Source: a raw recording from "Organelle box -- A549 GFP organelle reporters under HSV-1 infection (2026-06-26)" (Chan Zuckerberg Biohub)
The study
Live A549 human lung adenocarcinoma cells, each well carrying one GFP-tagged organelle marker, are left uninfected or given mCherry-tagged herpes simplex virus 1 (HSV-1) at MOI 3 and imaged on a spinning-disk confocal.

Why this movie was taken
It is one of 32 infected fields (wells B3, C3) with this marker, alongside 9 uninfected fields (well A3); it was not chosen for what it shows. Four panels show one field. Top left: GFP-tagged SLC3A2, a plasma membrane marker, as the archive's maximum projection, which may not span the cells' full depth. Top right: label-free phase reconstructed from brightfield, one plane. Bottom left: the virus's mCherry, which fills infected cells, one plane. Bottom right: Hoechst (DNA), one plane. There are 7 frames, at 0, 3, 6, 9, 12, 15 and 18 h after virus was added; 0.352 µm per pixel. Cells can move, divide or detach unseen between frames. Fluorescence is reduced in size and shown at gamma 0.7 with fixed contrast; the brightest parts can saturate. Bleaching, drift and focus are uncorrected. Fields of one well may overlap and are not independent replicates.

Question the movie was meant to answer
What, if anything, changes in the plasma membrane marker, cell shape, nuclei and viral mCherry over 18 h after adding HSV-1, and when?

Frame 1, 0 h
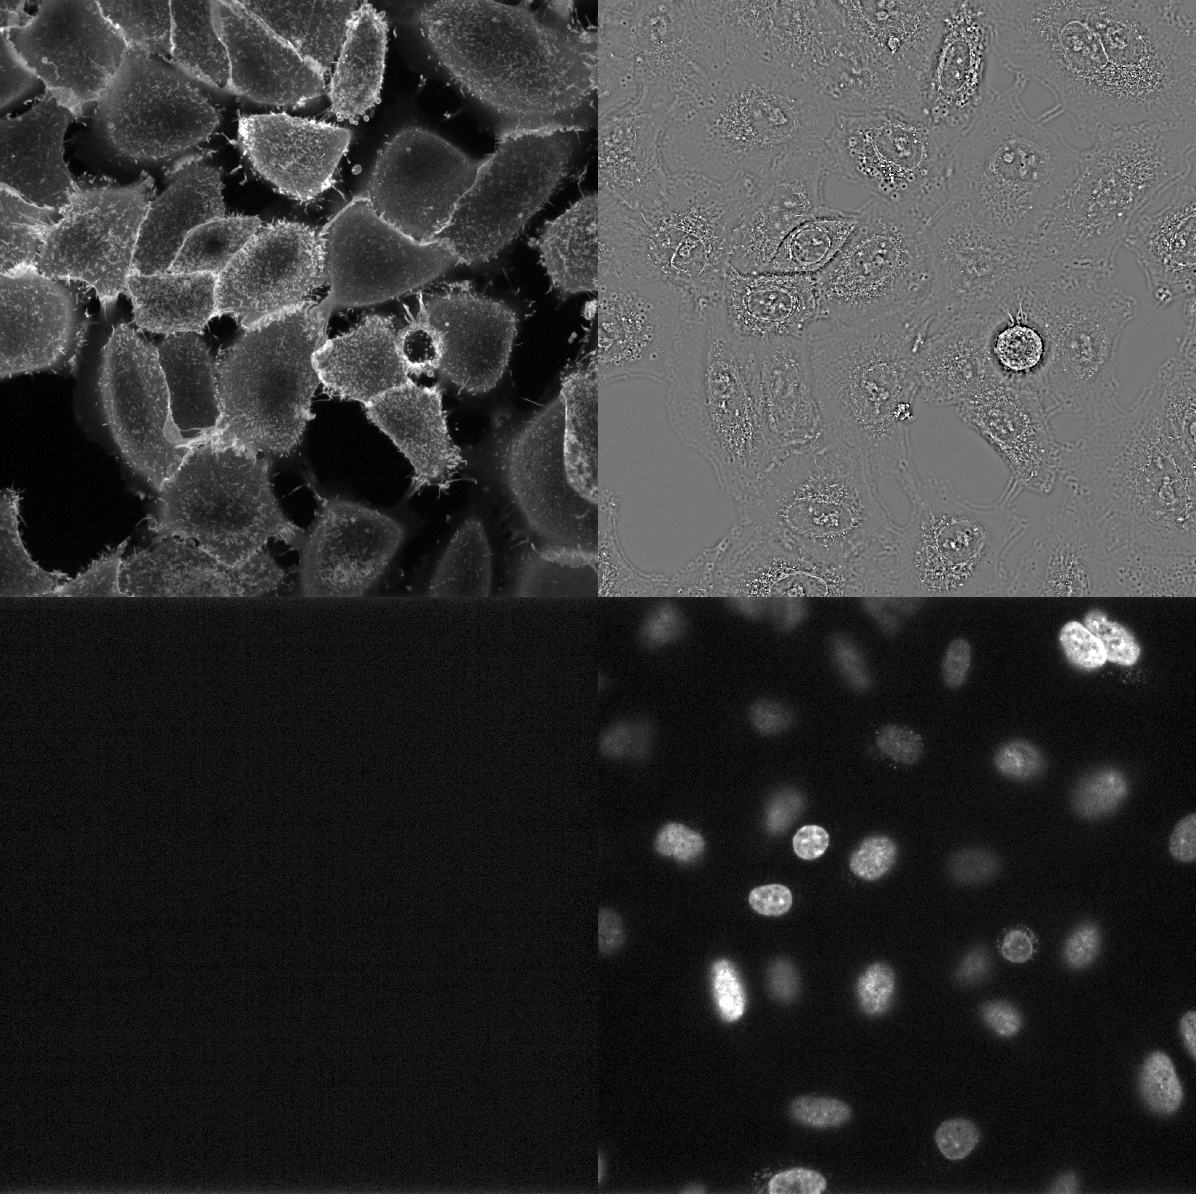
These A549 lung epithelial cells carry GFP on SLC3A2 (CD98 heavy chain), the glycoprotein that brings amino acid transporters such as LAT1 to the cell surface and also binds integrin tails, so the marker reports both membrane shape and a working surface protein. In other work, HSV-1 fuses with the cell membrane or endosomes, delivers its genome to the nucleus, replicates there and remodels chromatin, cytoskeleton and adhesion. CD98 has also been implicated in nuclear egress of HSV-1. At MOI 3, most cells should receive infectious virus if the titre holds for A549.

At 0 h the cells look uninfected: mCherry is at background, so no viral reporter expression is detectable, though this cannot exclude virions already bound. The cells form a spread, subconfluent sheet. SLC3A2 lines their contacts, speckles their surfaces with short, probably microvillar projections, and extends into fine protrusions at free edges. Its level varies between cells. Most nuclei are smooth ovals, with nucleoli visible in phase, and one large cell appears binucleate. One cell is already round, held by retraction fibres, with a small, ring-like Hoechst signal and surrounding puncta. It may be dying or poorly attached, so rounding alone will not prove infection.

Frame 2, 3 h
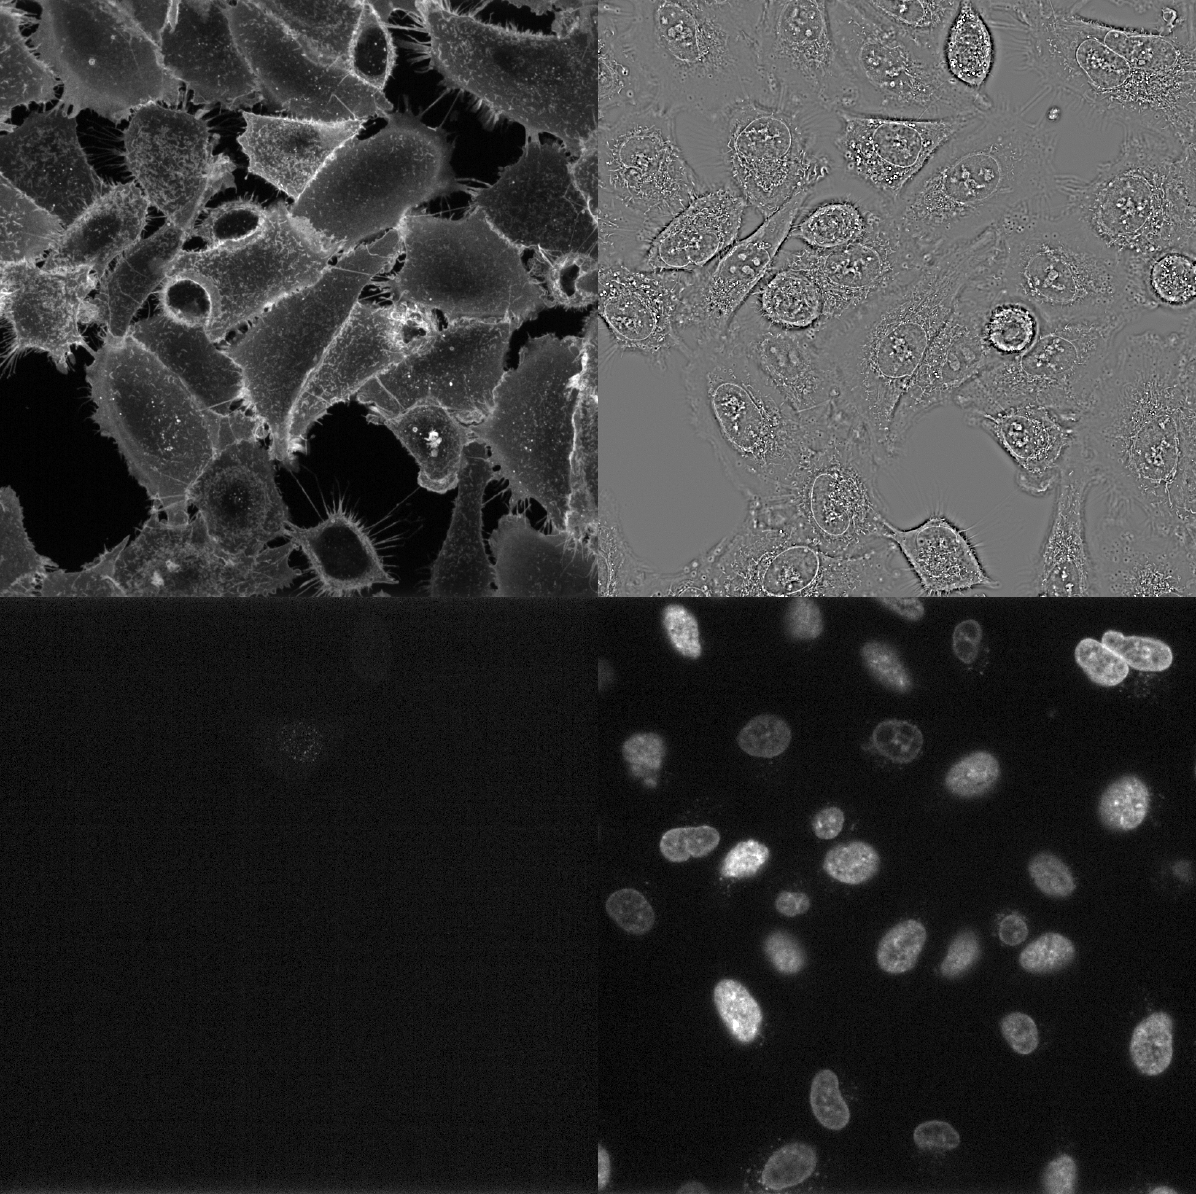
Viral gene expression is probably starting in two cells. Faint mCherry, grainy over the nucleus of one, has appeared in an angular cell in the upper part of the sheet and more weakly in the narrow spindle cell nearby. Autofluorescence is unlikely, because neither cell showed it at 0 h and uninfected fields stay at background. Both nuclei, evenly stained at 0 h, now carry Hoechst at the rim and around dark voids. In other work, HSV-1 replication compartments push host chromatin aside, but these voids could also be nucleoli, made clearer by sharper focus.

Elsewhere cells change shape without detectable mCherry. Two small, adjacent cells have rounded, their nuclei look smaller, and SLC3A2 now rings them; the dark centres may be tops missed by the projection. A lower cell has contracted, leaving SLC3A2-lined retraction fibres. Early infection, stress or ordinary motility could all explain these few cells, since the sheet as a whole still covers most of the ground. A few cells show bright SLC3A2 clumps, perhaps endocytosed protein or membrane folds, but most keep the marker at their edges.

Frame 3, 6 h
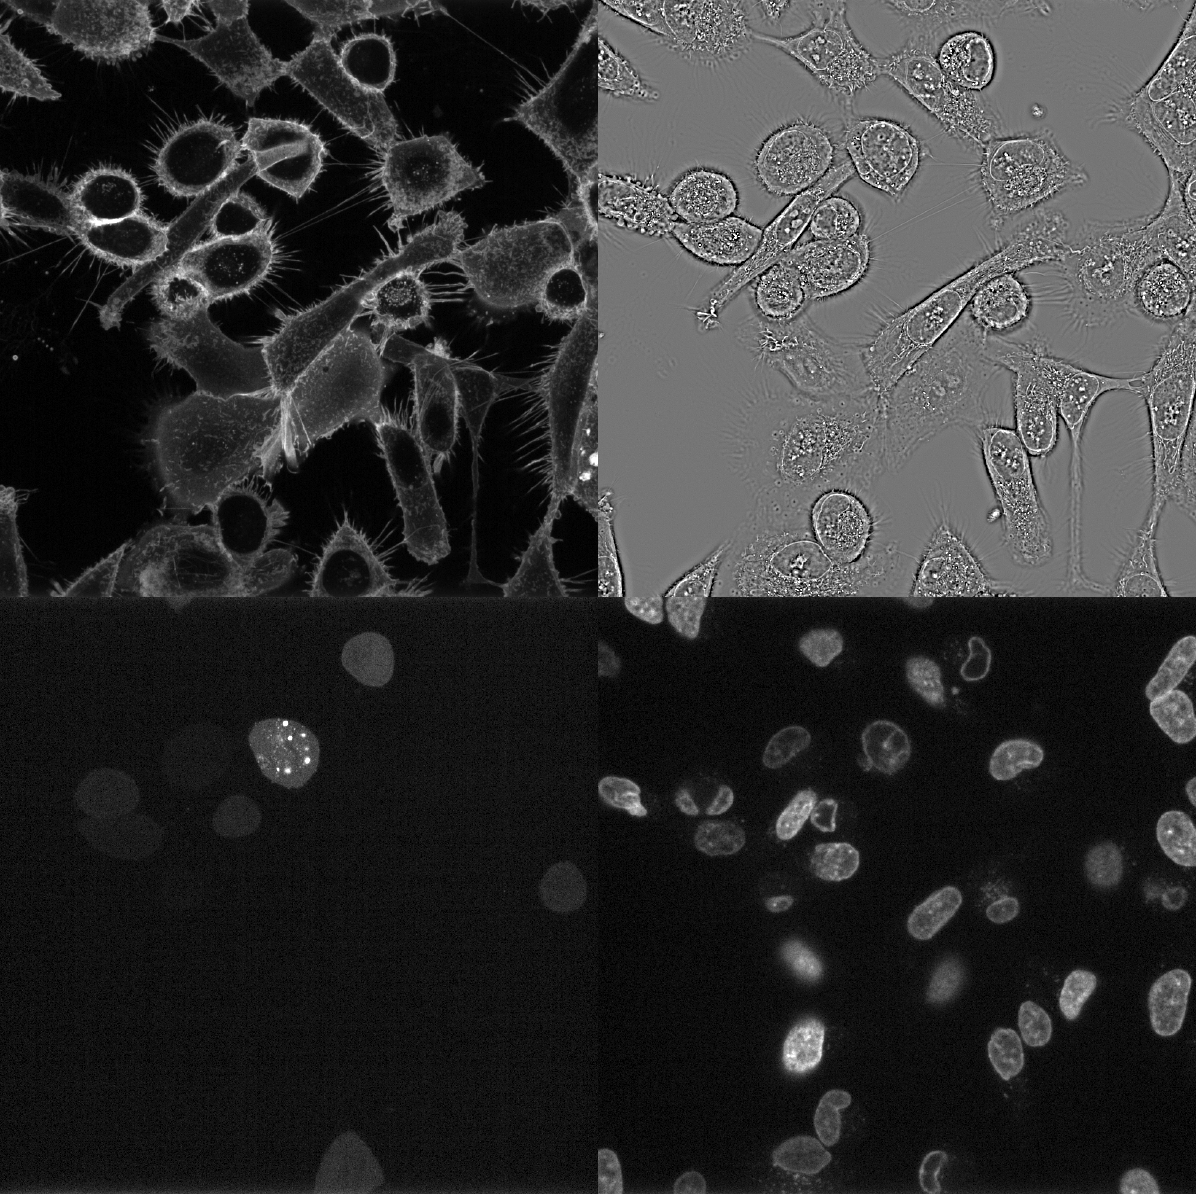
HSV-1 infection is now established in a minority of cells. About nine have detectable mCherry, two of them barely, up from two at 3 h. Both 3 h candidates have brightened several-fold; the spindle cell has rounded and the angular cell has gained bright puncta, perhaps aggregates or vesicles. Several reporter-positive cells have hollow nuclei, with Hoechst confined to a rim or crescent. This strengthens the replication-compartment reading, because expanding viral compartments push host chromatin outward, though they are not labelled here.

The sheet has broken into clusters and single cells, and the area covered by SLC3A2-labelled cells has fallen from about 88% to 54%. Cells pull away from their neighbours, leaving SLC3A2-lined retraction fibres, while the marker remains at the membrane. Its dark centres probably reflect tall cells whose tops lie outside the projection. Uninfected fields spread and close up over these hours, so ordinary motility is a poor explanation. Adding virus probably triggers the contraction, yet some rounded cells lack mCherry, so it can precede visible reporter. Several flat, reporter-negative cells persist in the middle of the field.

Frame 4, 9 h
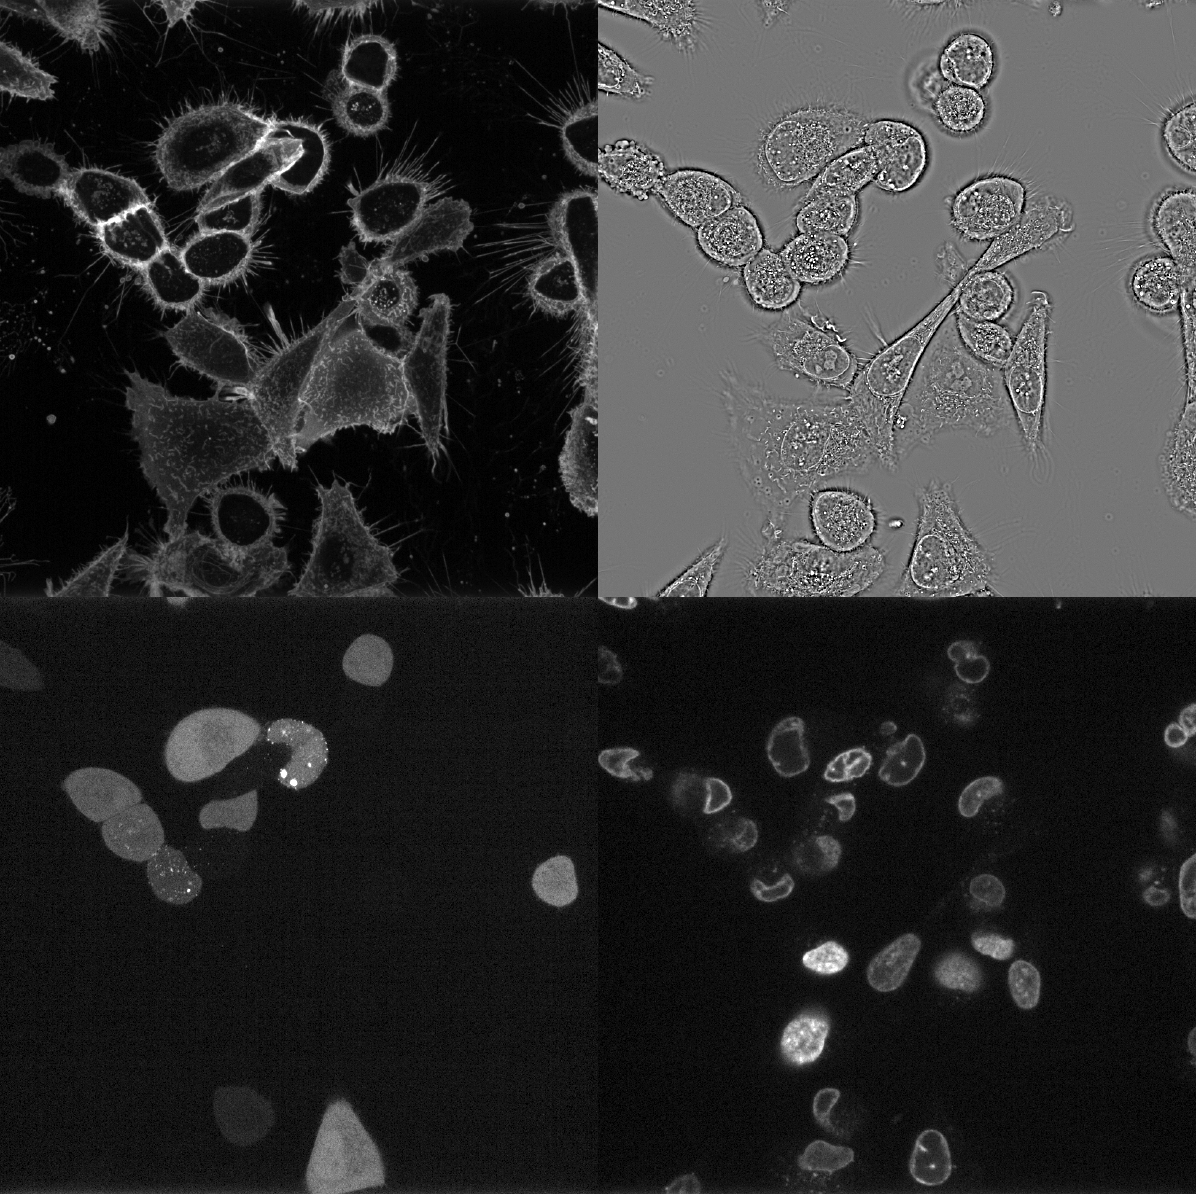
HSV-1 gene expression is rising in infected cells and becoming detectable in more of them: about 12 now have clear mCherry, up from nine, and a few more are faint. The large cell beside the punctate cell was barely detectable at 6 h and is now among the brightest; its nucleus has grown from about 180 to 260 µm² in section and hollowed, with Hoechst at the rim. This fits expanding replication compartments, although a shifted focal plane could add to the growth. The long cell next to it has shortened, and its chromatin already forms a rim and strands although its mCherry is only faint.

Rounding is already reversing in two infected cells. The large cell and the lower angular cell, contracted at 6 h, have spread again while their mCherry rose. Others stay rounded but hold together in a chain, with SLC3A2 strongest where two reporter-positive cells meet. Small SLC3A2 patches now lie inside several chain cells beside their indented nuclei, perhaps internalised or Golgi protein. The central flat cells remain spread and reporter-negative, with mostly filled nuclei, suggesting delayed or absent infection.

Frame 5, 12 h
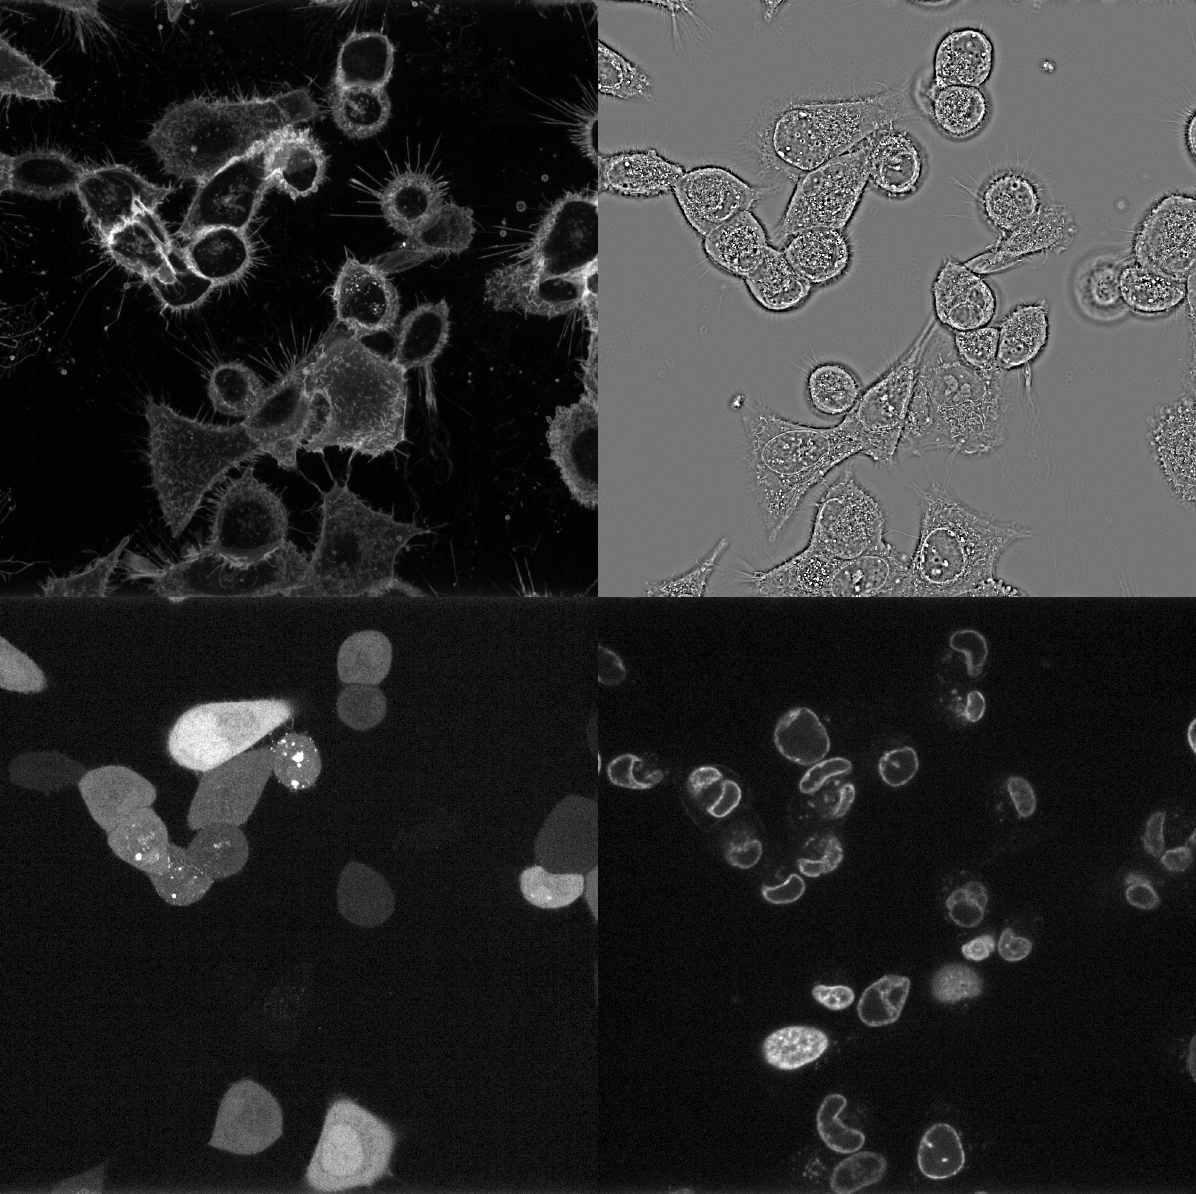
HSV-1 expression is spreading through the field and intensifying: about 20 cells now have clear mCherry, up from about 12. The brightest, the large upper cell and the lower angular cell, have stayed spread since flattening again and have hollow nuclei, so rounding does not track reporter level.

Infection is probably now reaching the central flat cells. One nucleus that was mostly filled at 9 h has become hollow with chromatin strands, and only faint, grainy signal marks that area. This supports nuclear remodelling before clear reporter. Two flat neighbours keep filled nuclei, while two other reporter-negative cells have contracted, one rounding up and one leaving SLC3A2-lined retraction fibres.

Beside the punctate cell, a reporter-positive cell and its faintly positive long neighbour now look like one body with two nuclei, no SLC3A2 boundary and even mCherry. The body is about twice the brighter partner's area at slightly higher intensity, so new reporter has been made as well as shared. Fusion would explain this, but overlap or movement remains possible. SLC3A2 persists at membranes and is strongest at folded contacts in the chain, so cell–cell adhesion still outlasts spreading.

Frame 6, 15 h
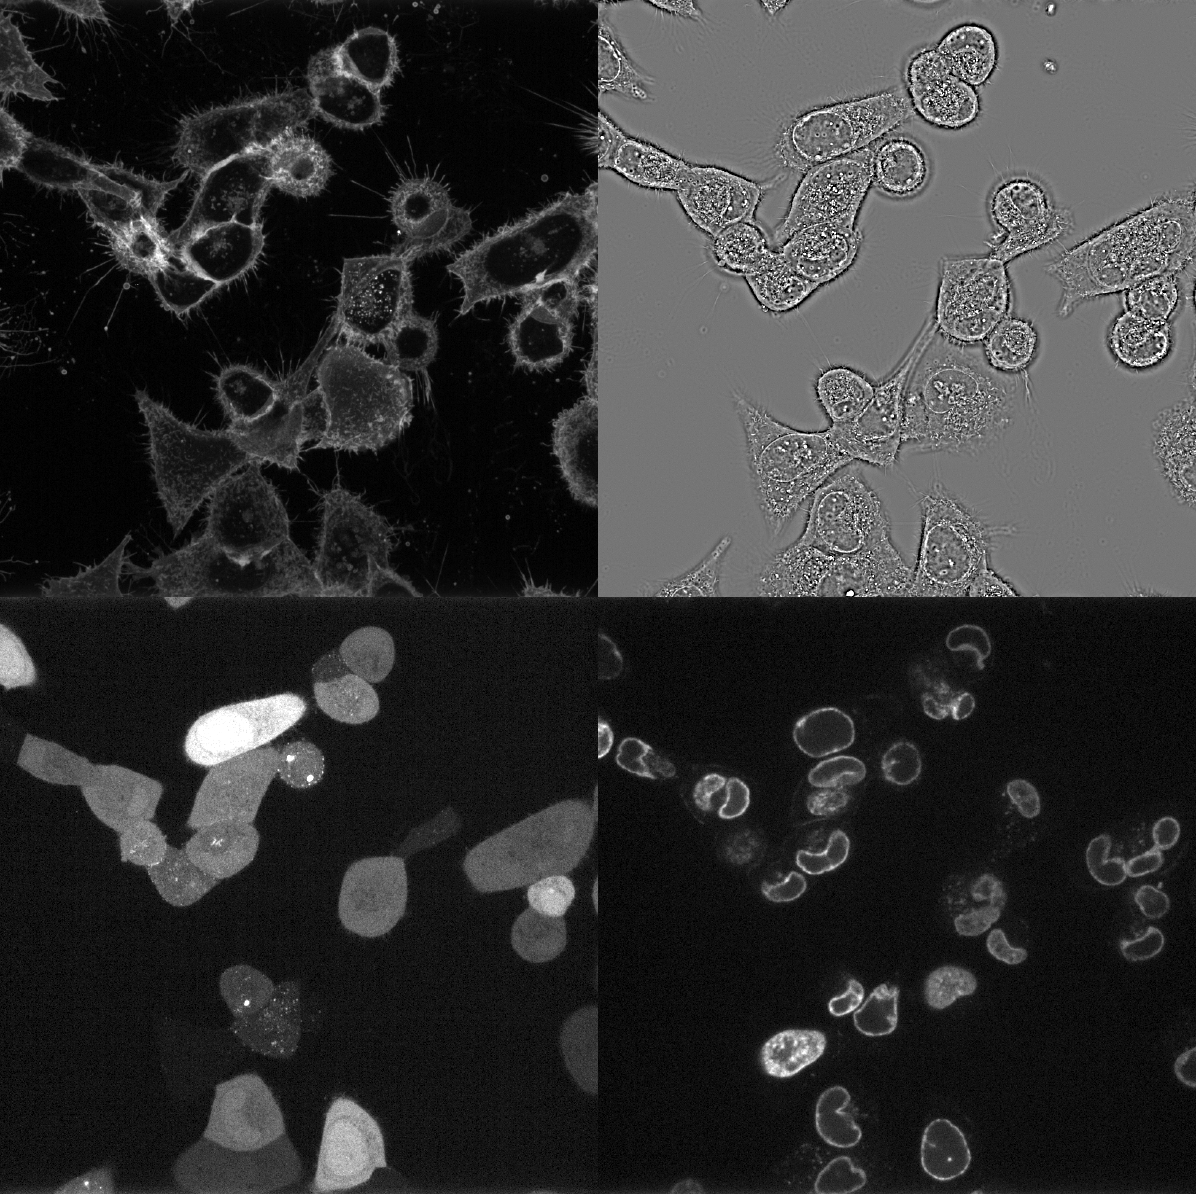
HSV-1 is now expressed in most cells in the field: nearly 30 have detectable mCherry, up from about 20. The central flat cell whose nucleus had hollowed by 12 h now has clear, grainy mCherry, and its rounded neighbour has switched on too. That strengthens the case for nuclear remodelling before visible reporter. The flat cell beside them is barely above background, with coarser chromatin; another, with a filled but indented nucleus, remains negative, perhaps infected later. In the brightest cells mCherry is stronger over the nucleus than the cytoplasm, as it was at 9 and 12 h, probably because soluble reporter enters it and chromatin-cleared space holds more.

Cell fusion looks more likely. The merged body beside the punctate cell still has two nuclei, even mCherry and no SLC3A2 boundary between them. The large cell at the sheet's opposite side has spread out from a rounder shape and may enclose several nuclei, and the central reporter-positive cell has apparently absorbed a small neighbour, though overlap could mimic both. SLC3A2 still outlines cells, so infection has not visibly stripped it from the surface.

